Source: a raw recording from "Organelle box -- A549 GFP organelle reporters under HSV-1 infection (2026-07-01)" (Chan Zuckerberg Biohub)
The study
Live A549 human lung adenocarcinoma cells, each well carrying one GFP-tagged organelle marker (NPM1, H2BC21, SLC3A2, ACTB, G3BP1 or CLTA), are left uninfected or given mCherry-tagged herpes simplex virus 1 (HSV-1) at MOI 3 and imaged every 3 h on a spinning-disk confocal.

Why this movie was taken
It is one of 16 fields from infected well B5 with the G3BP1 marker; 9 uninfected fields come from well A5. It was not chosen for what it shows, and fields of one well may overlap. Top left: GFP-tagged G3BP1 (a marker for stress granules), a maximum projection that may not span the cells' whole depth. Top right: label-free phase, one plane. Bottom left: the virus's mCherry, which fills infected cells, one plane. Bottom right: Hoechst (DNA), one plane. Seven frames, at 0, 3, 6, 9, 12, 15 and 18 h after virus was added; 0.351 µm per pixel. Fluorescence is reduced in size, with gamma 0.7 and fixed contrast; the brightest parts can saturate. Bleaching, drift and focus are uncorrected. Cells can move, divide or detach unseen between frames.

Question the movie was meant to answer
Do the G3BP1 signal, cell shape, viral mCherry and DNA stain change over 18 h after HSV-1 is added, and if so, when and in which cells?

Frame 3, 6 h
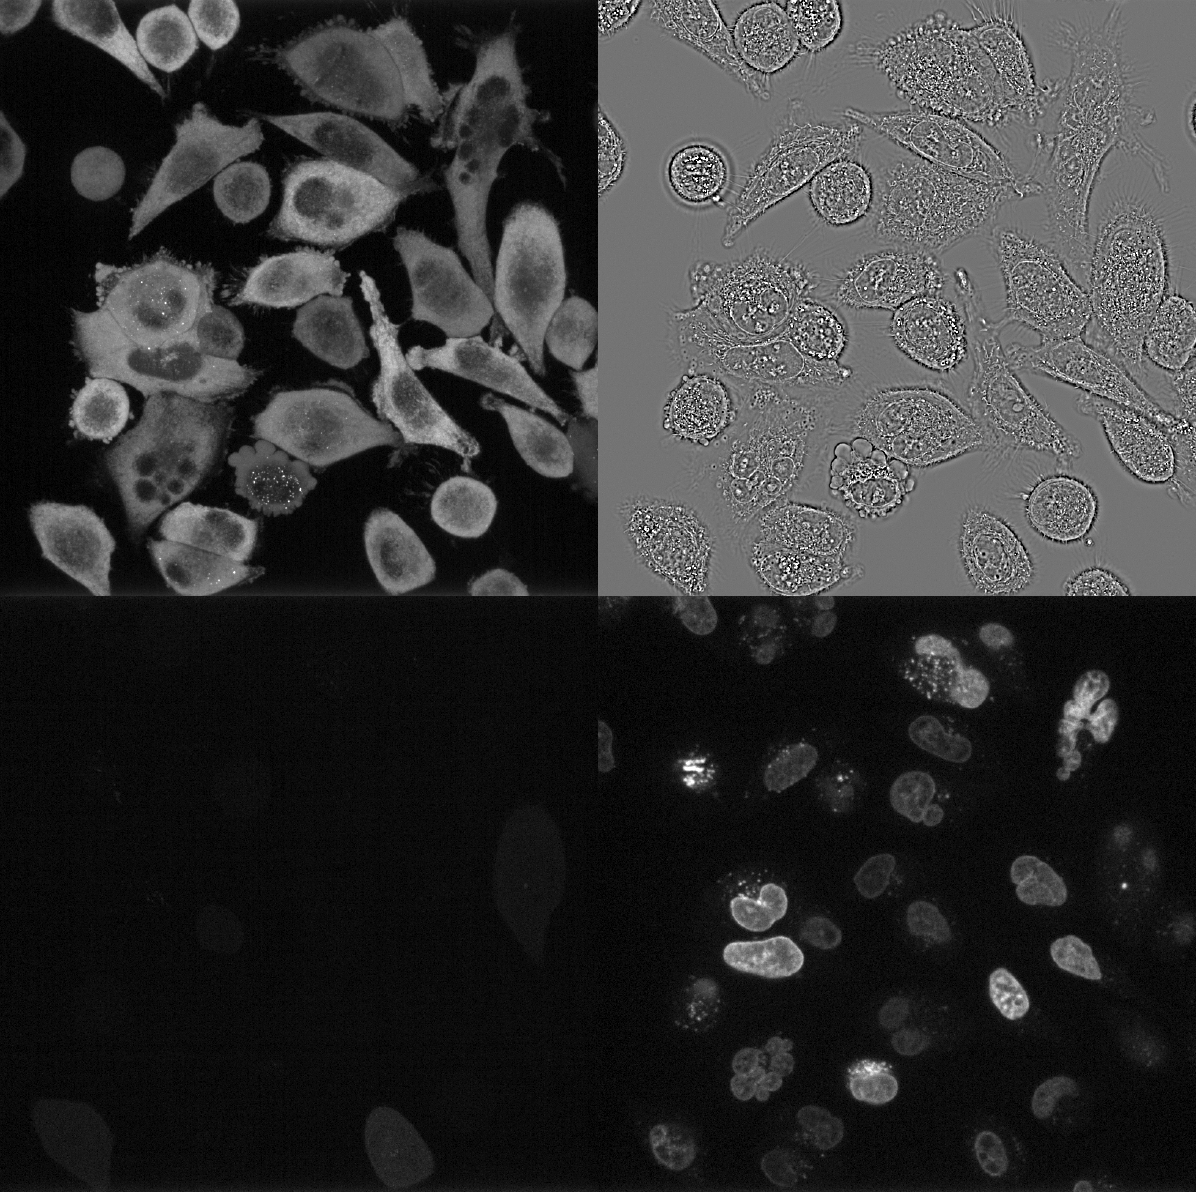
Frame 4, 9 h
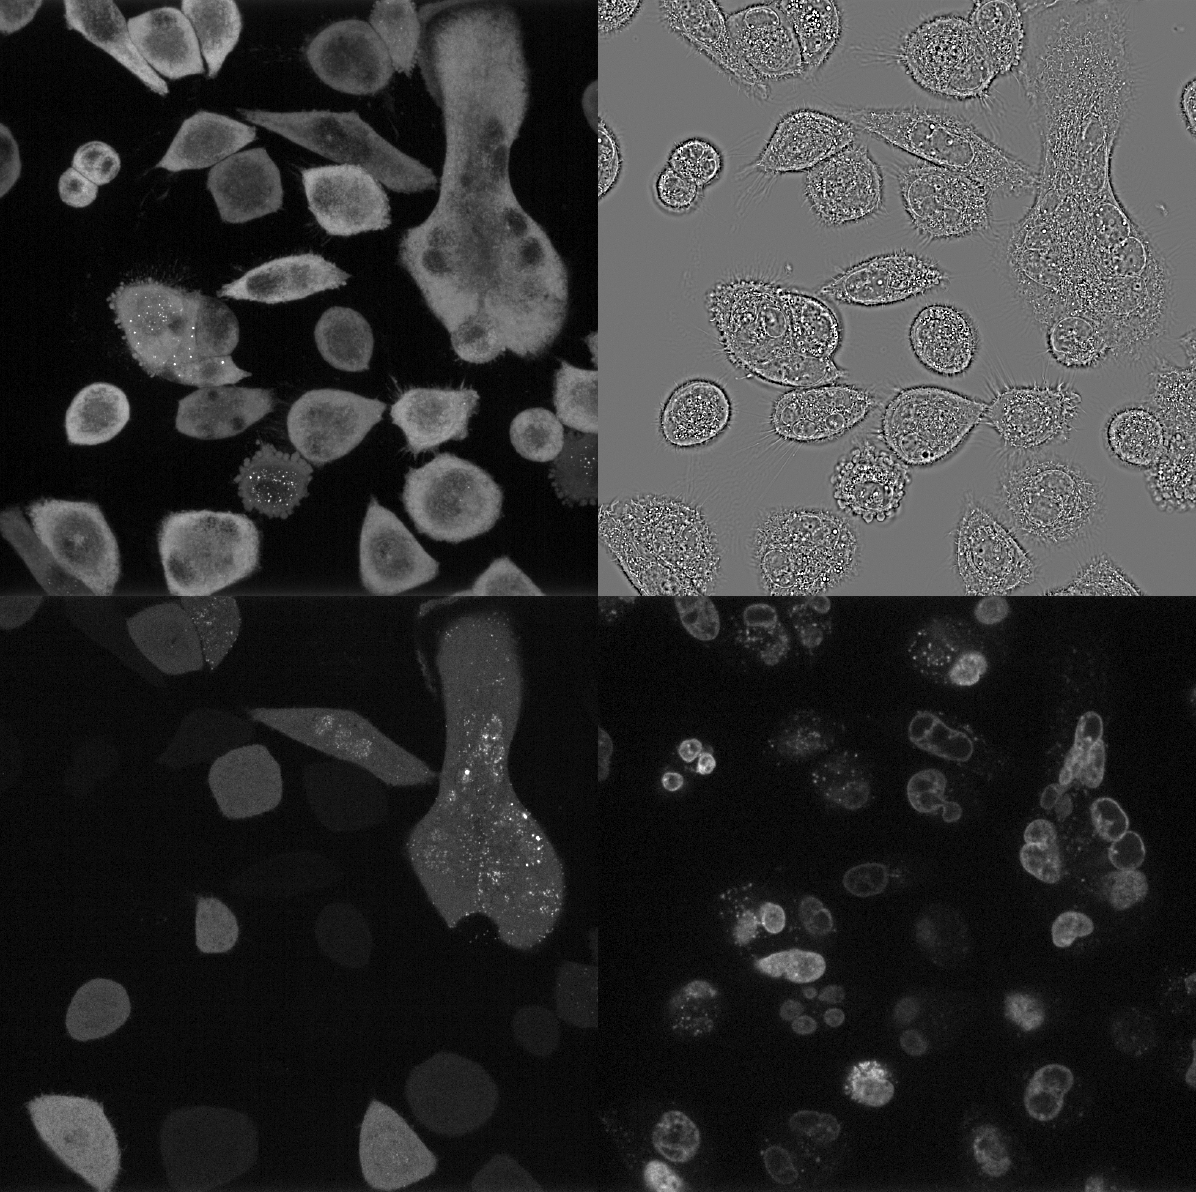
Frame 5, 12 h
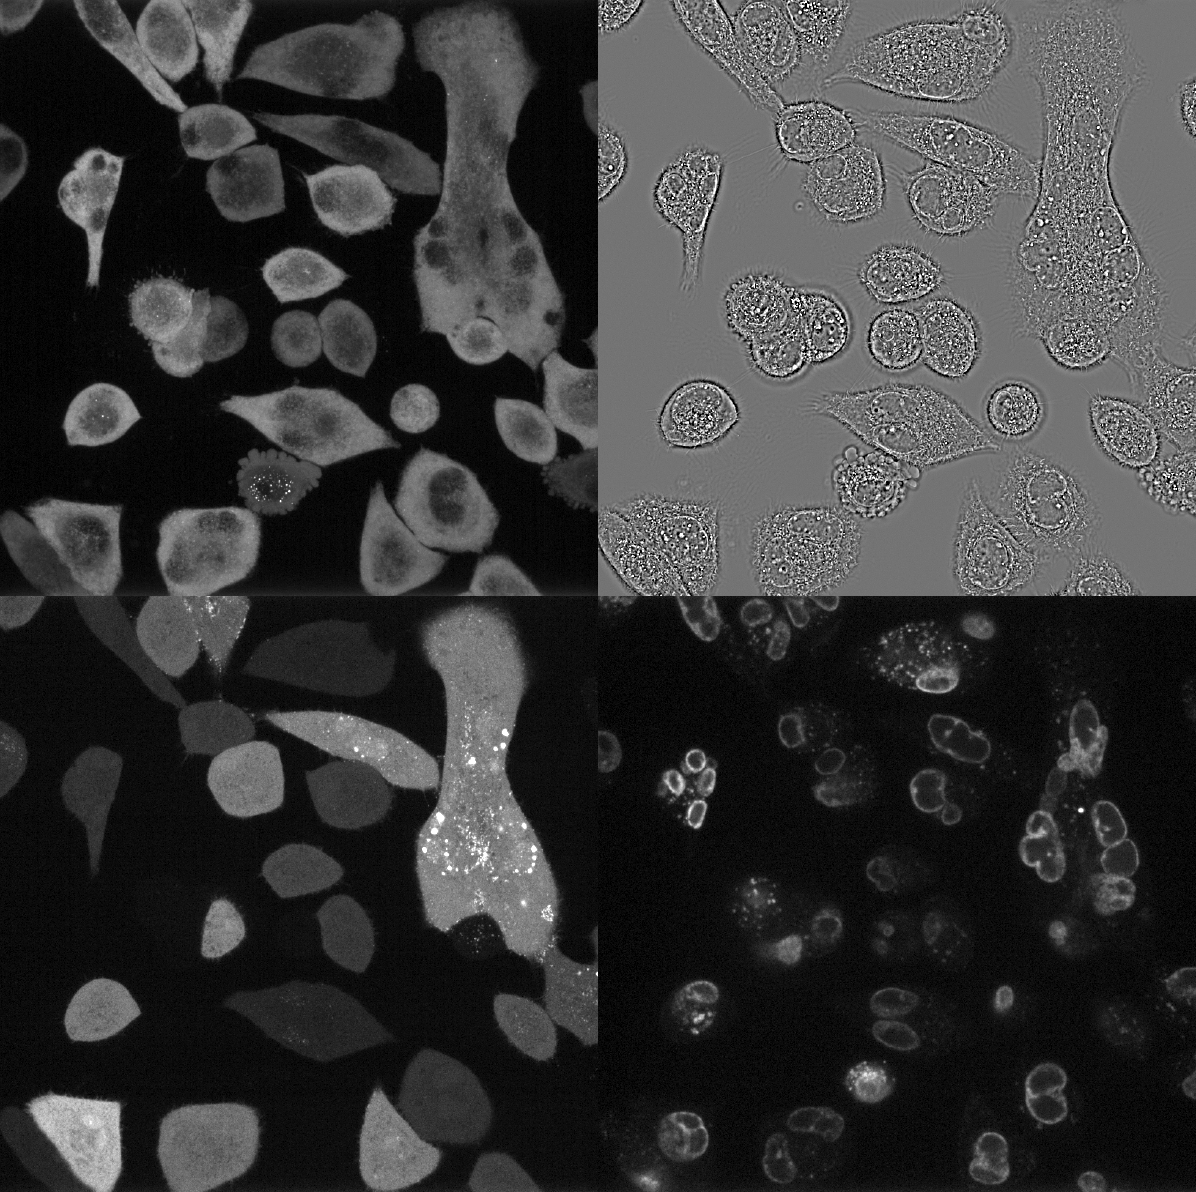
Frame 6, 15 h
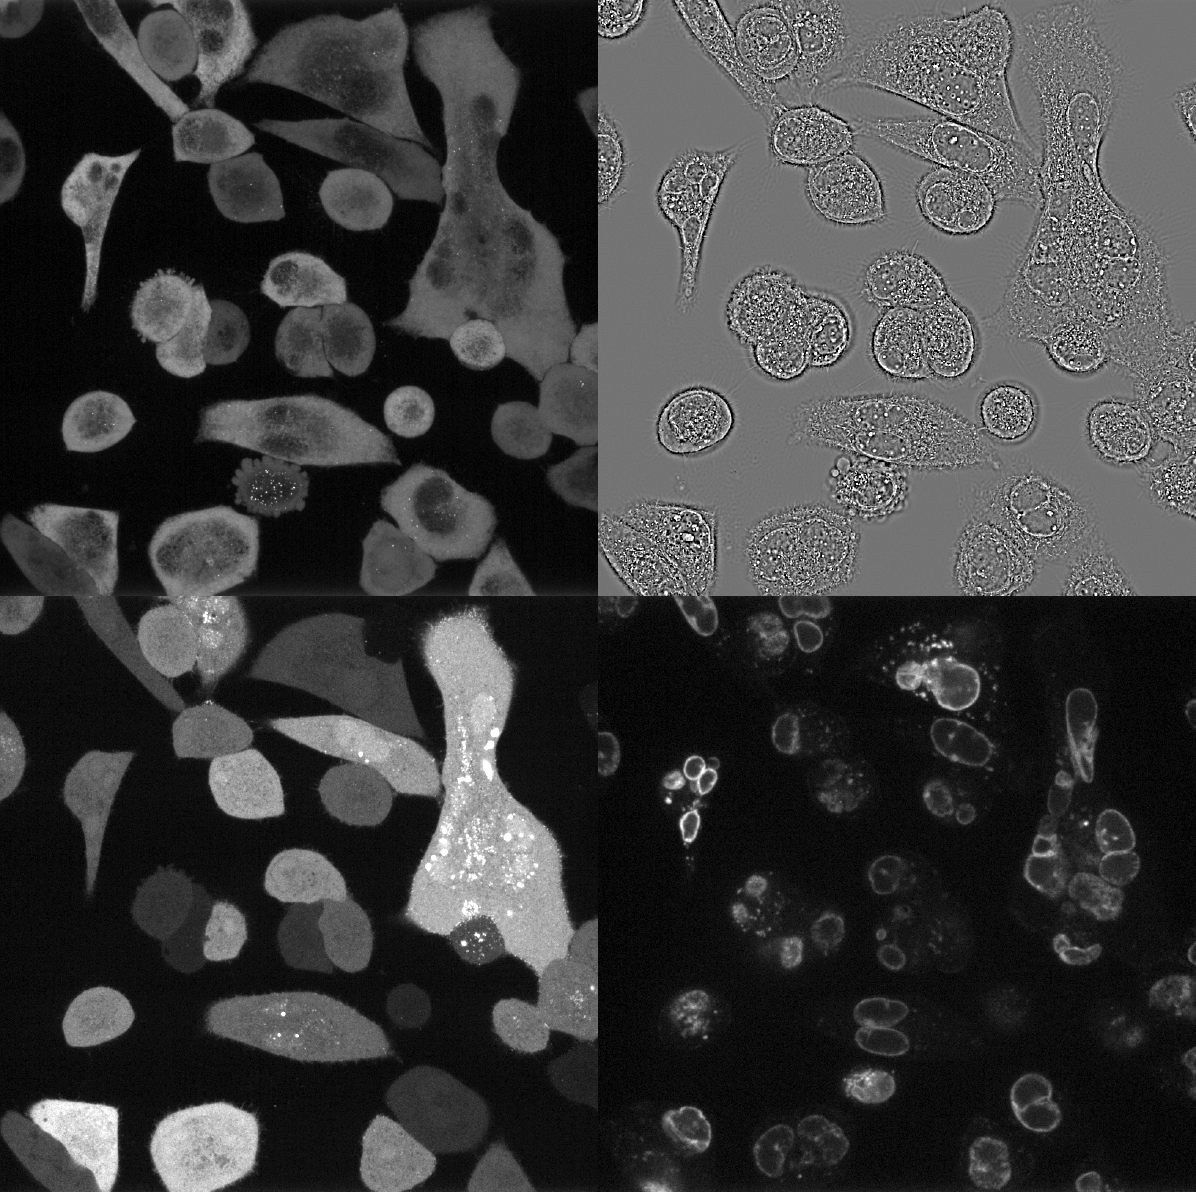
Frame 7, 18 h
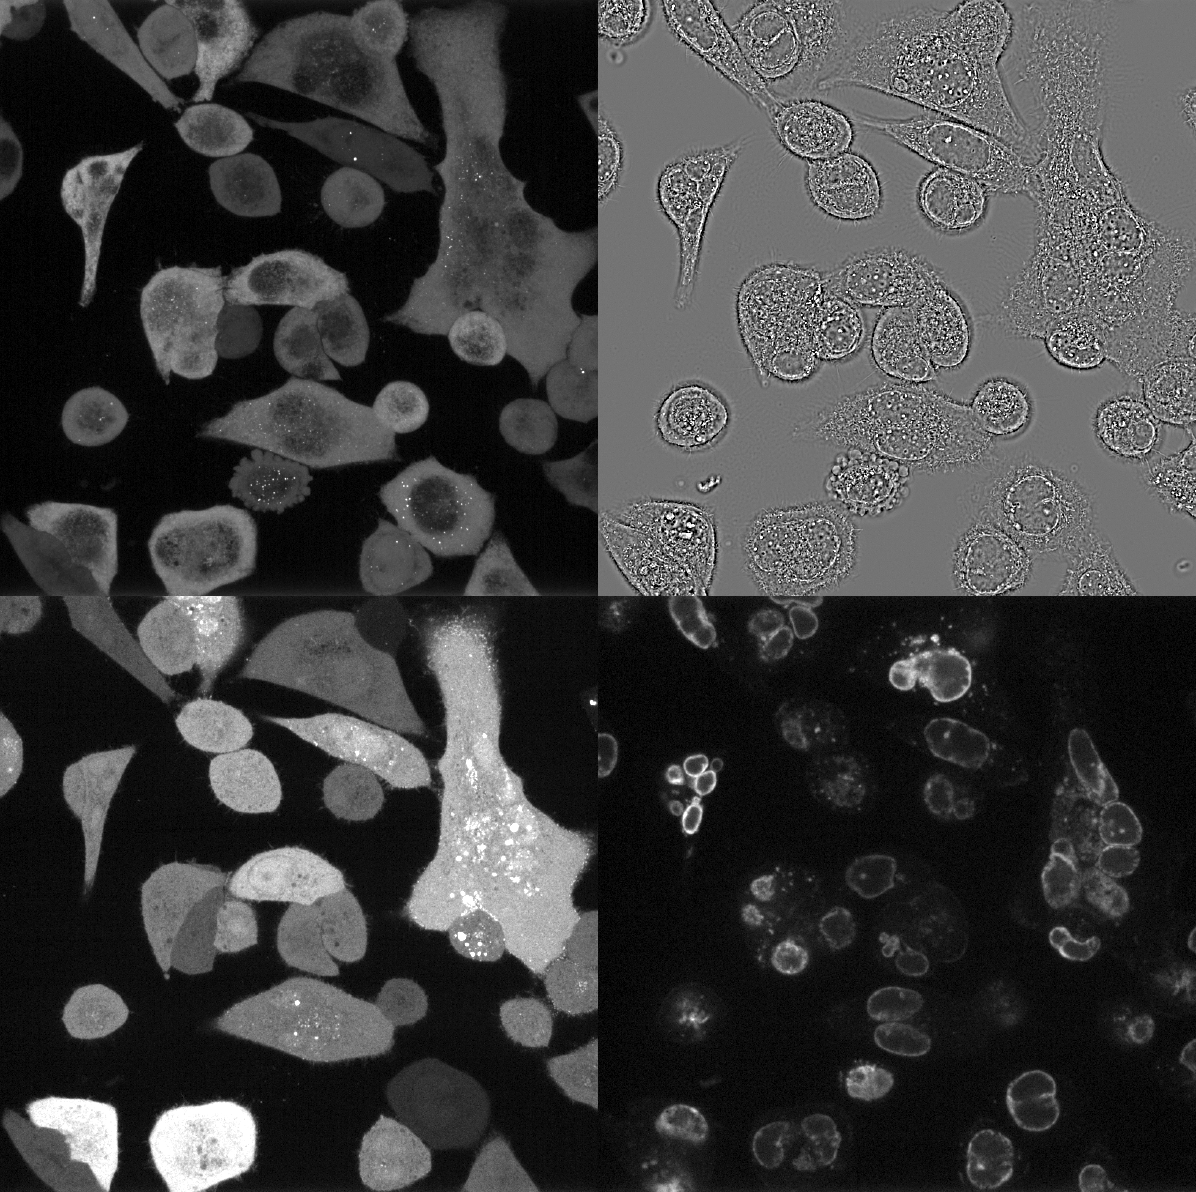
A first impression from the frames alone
At least three cells fuse into one syncytium within a single 3 h interval, just as reporter becomes detectable. Seen: at 6 h the lobed-nucleus cell, a bilobed-nucleus neighbour and an oval trinucleate cell are separate, and only the oval cell has clear mCherry. At 9 h one continuous body holds their apparent nuclei, with mCherry nearly even throughout. Known: HSV-1 gB, gD and gH/gL can drive fusion, but many wild-type strains fuse cells little. Inference: one early-expressing cell fused with reporter-negative neighbours soon after viral gene expression rose. The speed suggests a syncytial variant, high receptor levels or fusion-prone cells. Input virions could also have contributed to fusion.

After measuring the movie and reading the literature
Three neighbouring cells merge during herpes infection
In one of four infected fields examined, three neighbouring lung cancer cells, only one of them visibly making the virus's red marker, appear to have merged into one large cell between 6 and 9 hours after herpes simplex virus was added, a kind of fusion already known for this virus.

What could not be tested comes first. There is no membrane marker, no view inside the 3 h gap and no test of the viral fusogen, and the control comparison (a clear event in 1 of 4 infected fields, 0 of 2 uninfected) cannot show that infection is needed.

Within those limits the observation holds for one event. At 6 h three neighbours have separate outlines, and only the oval one has clear viral mCherry: 24.7 against a background of 11.3, with the others at 11.9 and 11.5. At 9 h one outline contains the matching nuclear groups, with mCherry about 120-140 in all three former territories and no step at the old borders. Its area, 3680 µm², is near the three cells' sum, 3268 µm². Two cells touching the body later are useful controls: both keep distinct mCherry, for example 184 and 301 against 579 at 15 h.

Some measurements are weaker. GFP within the body is uneven, 139 to 329, so its agreement with the parental mean may be partly chance; area reaches 4526 µm² by 12 h; mCherry is mildly graded at 12 h; and one control cell climbs to 70% of the body's mCherry by 18 h. The oval cell's nuclei were out of plane at 6 h. GFP is a maximum projection and could hide an overlap border, but mCherry and phase are single planes and agree.

The interpretation is partly supported. Newly made HSV-1 glycoproteins are the best explanation, on timing, the early-expressing partner and the literature, but the cause is inferred. Mixing the oval cell's 6 h signal would give about 4 units above background against about 123 seen, so expression rose strongly. At MOI 3 the neighbours are reporter-negative, not demonstrably uninfected.

Repeats are weak. In B_5_3 a positive round cell and a reporter-negative neighbour look like one body at 9 h, but mCherry shows a step by 12 and 15 h, against full fusion. A second B_5_3 body has no visible early-expressing parent. B_5_13 gains a visible nucleus that could have been out of plane. B_5_4 shows none, nor do two uninfected fields by eye. Multinucleate cells pre-exist without virus.

Input-virion fusion is unlikely: the published case appears within an hour at MOI 50 with a special strain. A uniformly syncytial stock is also unlikely; a minority variant, a susceptible cell or spontaneous fusion remain open.

No paper accompanies the data. The nearest study already shows an early window for drug-induced fusion by wild-type HSV-1 and a gB mutant that prefers uninfected neighbours. What is left is one time-lapse example in A549 cells.

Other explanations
1. Cells overlap or abut but stay separate (about 7%). For: no membrane marker, 3 h gaps, GFP uneven within the body, a B_5_3 look-alike that later shows an mCherry step. Against: even mCherry at 9 h over all three territories, and two touching cells that give sharp borders.
2. A multinucleate cell moved in and the others left (about 2%). Against: the nuclear groups match in shape and place. Not trackable between frames.
3. Failed division or pre-existing multinucleation (about 1% for this event). For: multinucleate and lobed nuclei exist at 0 h and in uninfected wells, so nuclear counts alone are unsafe. Against: three separate outlines at 6 h.
Causes, if fusion is real:
4. Input virions, fusion from without (about 7%). Against: published cases appear at 30-45 min with a special strain at MOI 50 (PMC1779275); nothing had merged here by 6 h.
5. Spontaneous A549 fusion (about 8%). 0 of 2 uninfected fields, too few to exclude it.
6. Other or unresolved (about 10%), including response to stress or rounding.
7. Within the viral explanation, a syncytial variant or unusually susceptible cell: untestable, as strain, sequence and receptor level are not given. One clear event in four fields argues against a uniformly syncytial stock.
8. Neighbours uninfected or infected but not yet expressing: not resolvable at MOI 3.

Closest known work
PMC5962101 (passages read). Nearest. HSV-1 KOS, 17 or F in Vero and BHK cells. Salubrinal makes wild-type virus fuse cells; added by 4 h fusion is full, at 6 h half, at 8-10 h none because cells have rounded. A gB syncytial mutant prefers adjacent uninfected cells. Same: HSV-1, similar MOI, early fusion window, fusion with neighbours. Different: drug or mutant, endpoint assays in the passages read, not A549. Left as new: only one time-lapse example in A549 with a cytoplasmic viral reporter, without drug.
PMC1779275 (passages read): ANG path fusion from without in CHO-nectin-2, MOI 50, evident at 30-45 min. Same: HSV-1 cell fusion. Different: strain, timing, no viral synthesis.
PMC10675736 (passages read): two clinical strains differ in Vero syncytia, one showing only a small portion of membrane fusion. Same: limited, strain-dependent fusion. Different: MOI 0.01, fixed at 24 h.
PMC13556964 (passages read): review of syncytium-forming HSV-1.
PMC5676043 (searched within): live reporter HSV-1; no cell-fusion passage returned.
PMC10892784, PMC2453120, PMC3131258: abstracts in search results only, not opened; hyperfusogenic or syncytial HSV-1.

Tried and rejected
A global GFP threshold at 6 h merged many cells into one area (8444 µm²); replaced by hand-seeded watershed. Its areas are approximate, and other seeds in that call (left1, low, spike, ul2) included several cells or failed and were not used. Automated per-cell mCherry at 9 h mixes cells and gave no formal probability of chance agreement. Nuclear counting as a fusion rate was rejected because multinucleate cells are common without virus. My first draft said most touching infected cells stay apart; that was by eye, so it is narrowed to the two measured cells. It also called B_5_3 (a) a similar event without reporting its later mCherry step. The 'stops merging' title was dropped for the same reason.
Processing: only GFP is a maximum projection, and that could hide a border between overlapping cells. mCherry, phase and Hoechst are single planes, so projection cannot have made the continuous mCherry, though a plane can miss a partition elsewhere. Reduction in size could hide a very thin gap; gamma was undone for measurement. No averaging over frames; the 3 h sampling hides the merger itself.
The other 12 infected and 7 uninfected fields were not opened.

